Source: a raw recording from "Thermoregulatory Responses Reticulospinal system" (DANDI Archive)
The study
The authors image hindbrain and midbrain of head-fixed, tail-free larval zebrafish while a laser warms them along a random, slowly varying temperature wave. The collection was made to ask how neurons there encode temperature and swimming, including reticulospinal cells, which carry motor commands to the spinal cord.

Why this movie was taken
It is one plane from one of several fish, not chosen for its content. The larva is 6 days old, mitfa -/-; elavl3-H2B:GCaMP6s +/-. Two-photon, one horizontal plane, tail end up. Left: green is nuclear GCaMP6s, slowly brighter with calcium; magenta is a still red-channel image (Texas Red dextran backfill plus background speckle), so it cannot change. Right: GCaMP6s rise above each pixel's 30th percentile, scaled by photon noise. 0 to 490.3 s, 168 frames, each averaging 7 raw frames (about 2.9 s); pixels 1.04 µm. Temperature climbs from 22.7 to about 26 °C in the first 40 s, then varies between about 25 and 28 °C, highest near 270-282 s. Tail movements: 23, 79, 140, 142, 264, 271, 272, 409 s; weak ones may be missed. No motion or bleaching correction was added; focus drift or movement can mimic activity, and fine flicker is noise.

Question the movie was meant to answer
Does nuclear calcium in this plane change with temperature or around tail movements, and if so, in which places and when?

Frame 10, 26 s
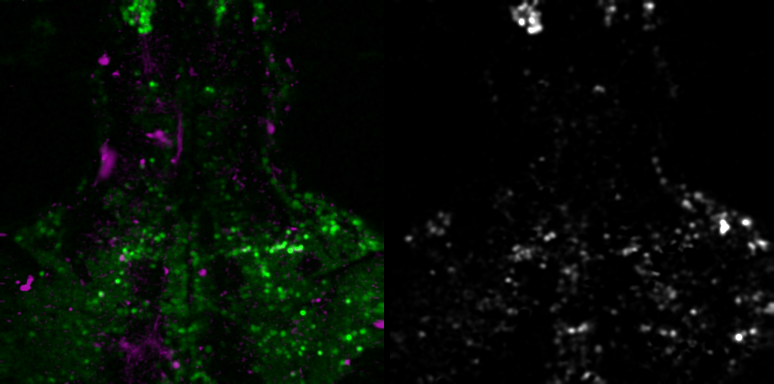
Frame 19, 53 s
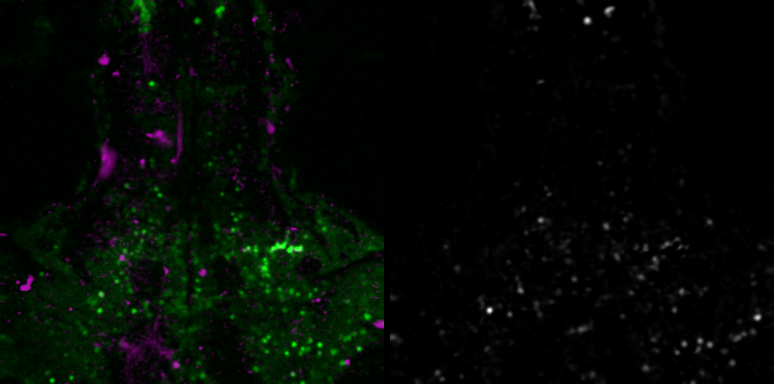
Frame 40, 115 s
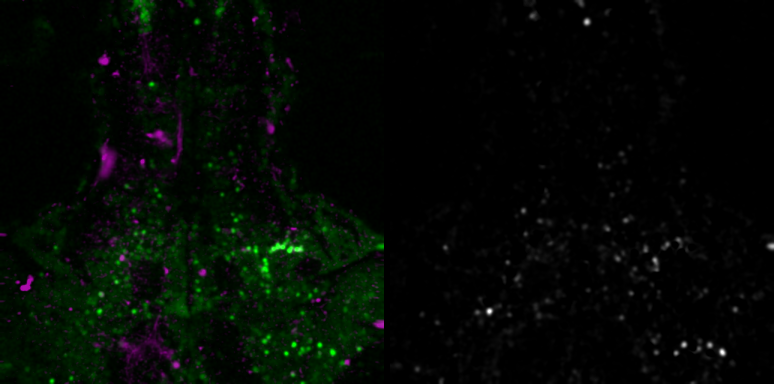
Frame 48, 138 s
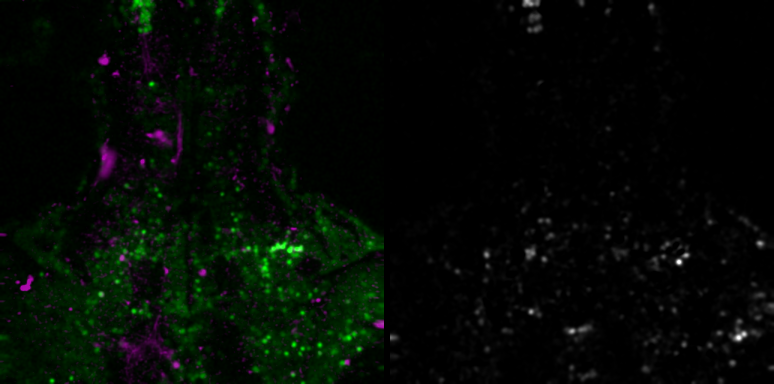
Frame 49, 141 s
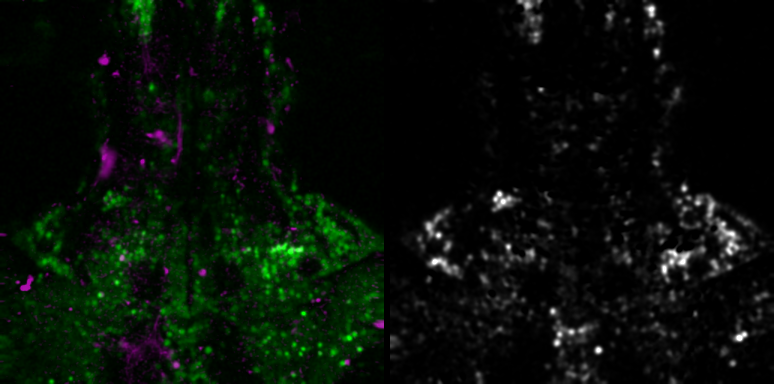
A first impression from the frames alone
Swims seem to recruit at least two different, repeatable cell patterns instead of one graded one. Seen: 26 s and 273 s share nearly the same picture: a thin edge file of dots, the same very bright nuclei inside the edge-file lobe, and a weaker opposite lobe. The bursts at 141-144 s and 291 s share another: a lattice filling the lobe, nuclei beside the dark oval near the transverse row, and the compact group opposite. The 82 s and 411 s bursts look intermediate. Inference: different cell sets repeating minutes apart suggest distinct movement types, such as turn direction or strength, instead of one generic swim signal. The notes treated this only as lobe balance. Serious rival: 141 and 291 s came with a tissue lurch in the same direction, which could bring the same different depth into focus each time. But 79 s also had a lurch and gave an intermediate pattern.

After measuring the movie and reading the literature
Two repeating cell patterns; movement link untested
In one zebrafish larva, five of six bursts of hindbrain activity fell into two repeating cell patterns and the sixth lay between them, but whether they mark different movements or partly a shift in imaging depth could not be decided.

What cannot be tested comes first. The reader proposed distinct movement types, but there is no signed tail angle or vigour, no adjacent plane of this fish, and no depth measure. One of the six bursts (291 s) has no detected movement at all. The cause is open.

What is seen is solid for this one plane of one fish. Using 56 lobe nuclei and baselines that end before each movement, 5 of 6 bursts form two families: 26, 82 and 273 s (0.62-0.82), and 144 and 291 s (0.76). Between families correlation is 0.10-0.25. The sixth, 411 s, lies between. Cells chosen on 82 against 144 s predict 26 against 291 s in 12 of 14 and 13 of 14 nuclei, and 43 of 56 overall. A single graded pattern does not describe this. The split sits mainly in the right lobe; in the left lobe families overlap (0.42-0.66), and outside the lobes it is weak.

Is it depth? Evidence conflicts. For: peak tissue displacement predicts pattern similarity (r 0.65, p 0.014), the lobe geometry looks different, and lobe nuclei with stable contrast show a smaller split. Against: frames 28 and 100 are displaced alike but look different (r 0.38), frames 10 and 28 are displaced oppositely but look alike (0.77), and patterns persist as tissue returns. My strongest earlier focus test does not survive: its windows touched movements in 4 of 6 events, and clean windows give r 0.25, p 0.16 for the low-response nuclei, no effect of pre-burst displacement, and only a marginal lobe-image effect (0.52, p 0.04); earlier windows give none. Stable-nucleus results also depend on window and tolerance (n 6 to 21).

Calcium-like decay argues against static anatomy alone, although tissue expansion recovers nearly as fast. Processing matters: averaging 7 raw frames blurs displaced and undisplaced tissue, a single plane cannot follow depth, and no motion correction was applied. These could create or exaggerate the split; contrast scaling and saturation do not.

None of four other measured fish shows a clean two-family split. I put genuine differences in cell recruitment at 45%, focus sampling at 40%, and movement types specifically at 20-25%. If real, it is a new place for a known kind of result: PMC7618495 already shows distinct cell sets for distinct swims, with kinematics. Neighbouring planes, a z-stack match per frame, and tail traces would decide.

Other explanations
1. Shifting focal plane samples different members of one active population: about 40%. For: peak displacement and expansion vs pattern r 0.65, p 0.014 (expansion alone 0.52, p 0.033; largest displacement in burst 0.41, p 0.050); lobe geometry differs between frames 10/94 and 50/100; small gap in stable lobe nuclei (within minus between 0.12-0.19; early windows 0.14-0.22, n 8-19). Against: my first pre-burst focus test (r 0.67, 0.74) used windows touching movements in 4 of 6 events. With clean windows it fails: low-response nuclei r 0.25, p 0.16; pre-burst displacement -0.07, p 0.52; right-lobe image 0.52, p 0.04; still earlier windows 0.13 to -0.31, none significant. Dropping 144 s gives p 0.23 for peak displacement. Clean-window stable nuclei at tolerance 2.0 (n 21) keep a gap of 0.48, not below random (Pearson p 0.19; Spearman gap 0.14, p 0.000), contrast r 0.86; at n 6-9 no gap.
2. Different movement types specifically: a subset of the leading reading, about 20-25%; no kinematics, and 291 s has no detected movement.
3. History: 291 s follows the 271-272 s movements by about 19 s; about 10%, not separable.
4. Static anatomy alone brought into view: about 5%. Set B falls 14.4, 5.0, 1.8 on frames 50-52 and rises from 49 to 50 while dy halves. Against this rejection: expansion recovers nearly as fast (-0.50, -0.29, -0.11), and frame 110 matches frame 51 in dy but not expansion.

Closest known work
Nearest, opened (passages): PMC7618495. In tethered larvae, reticulospinal activity falls into 8 functional archetypes for speed, direction and hunting turns. Same: repeatable cell sets differing between swims. Differs: identified reticulospinal cells, measured kinematics, 141,831 bouts from 67 animals.
PMC4841782 (opened, passages): H2B-GCaMP6f whole-brain maps of turn-related hindbrain activity in fictively swimming fish. Same: nuclear signals that differ with movement. Differs: classified movements, volumes.
PMC7318612 (opened, passages): axial shifts during locomotion distort single-plane two-photon signals. Same: the rival mechanism; it notes larger structures change little over a few microns. Differs: mouse synapses.
PMC9518861 and PMC3752323: search abstracts only; motion artefact correction, and spinal projection neurons in turns.
Left as new: only the place (lateral hindbrain lobe nuclei during temperature waves) and the 291 s burst without a detected movement, both unexplained.

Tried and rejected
My first reading, that pre-burst tissue appearance proves a focus artefact, is withdrawn: its windows included frames holding detected movements (23, 79, 140, 264 s), and clean windows removed most of the effect. An earlier version overlapping the bursts (r 0.84) is also discarded. Display saturation: under 0.4% of any right-panel frame. In-plane misregistration: split survives rigid and local registration. Quiet-frame displacement model: r -0.20 to 0.34. Outside the lobes, the Pearson gap in stable nuclei did not differ from unstable ones (p 0.12-0.43; clean windows 0.12-0.24), though early windows differed at wider tolerances (p 0.014, 0.008). Spearman results were mixed. Many related tests were run on 6 events without multiple-comparison correction.

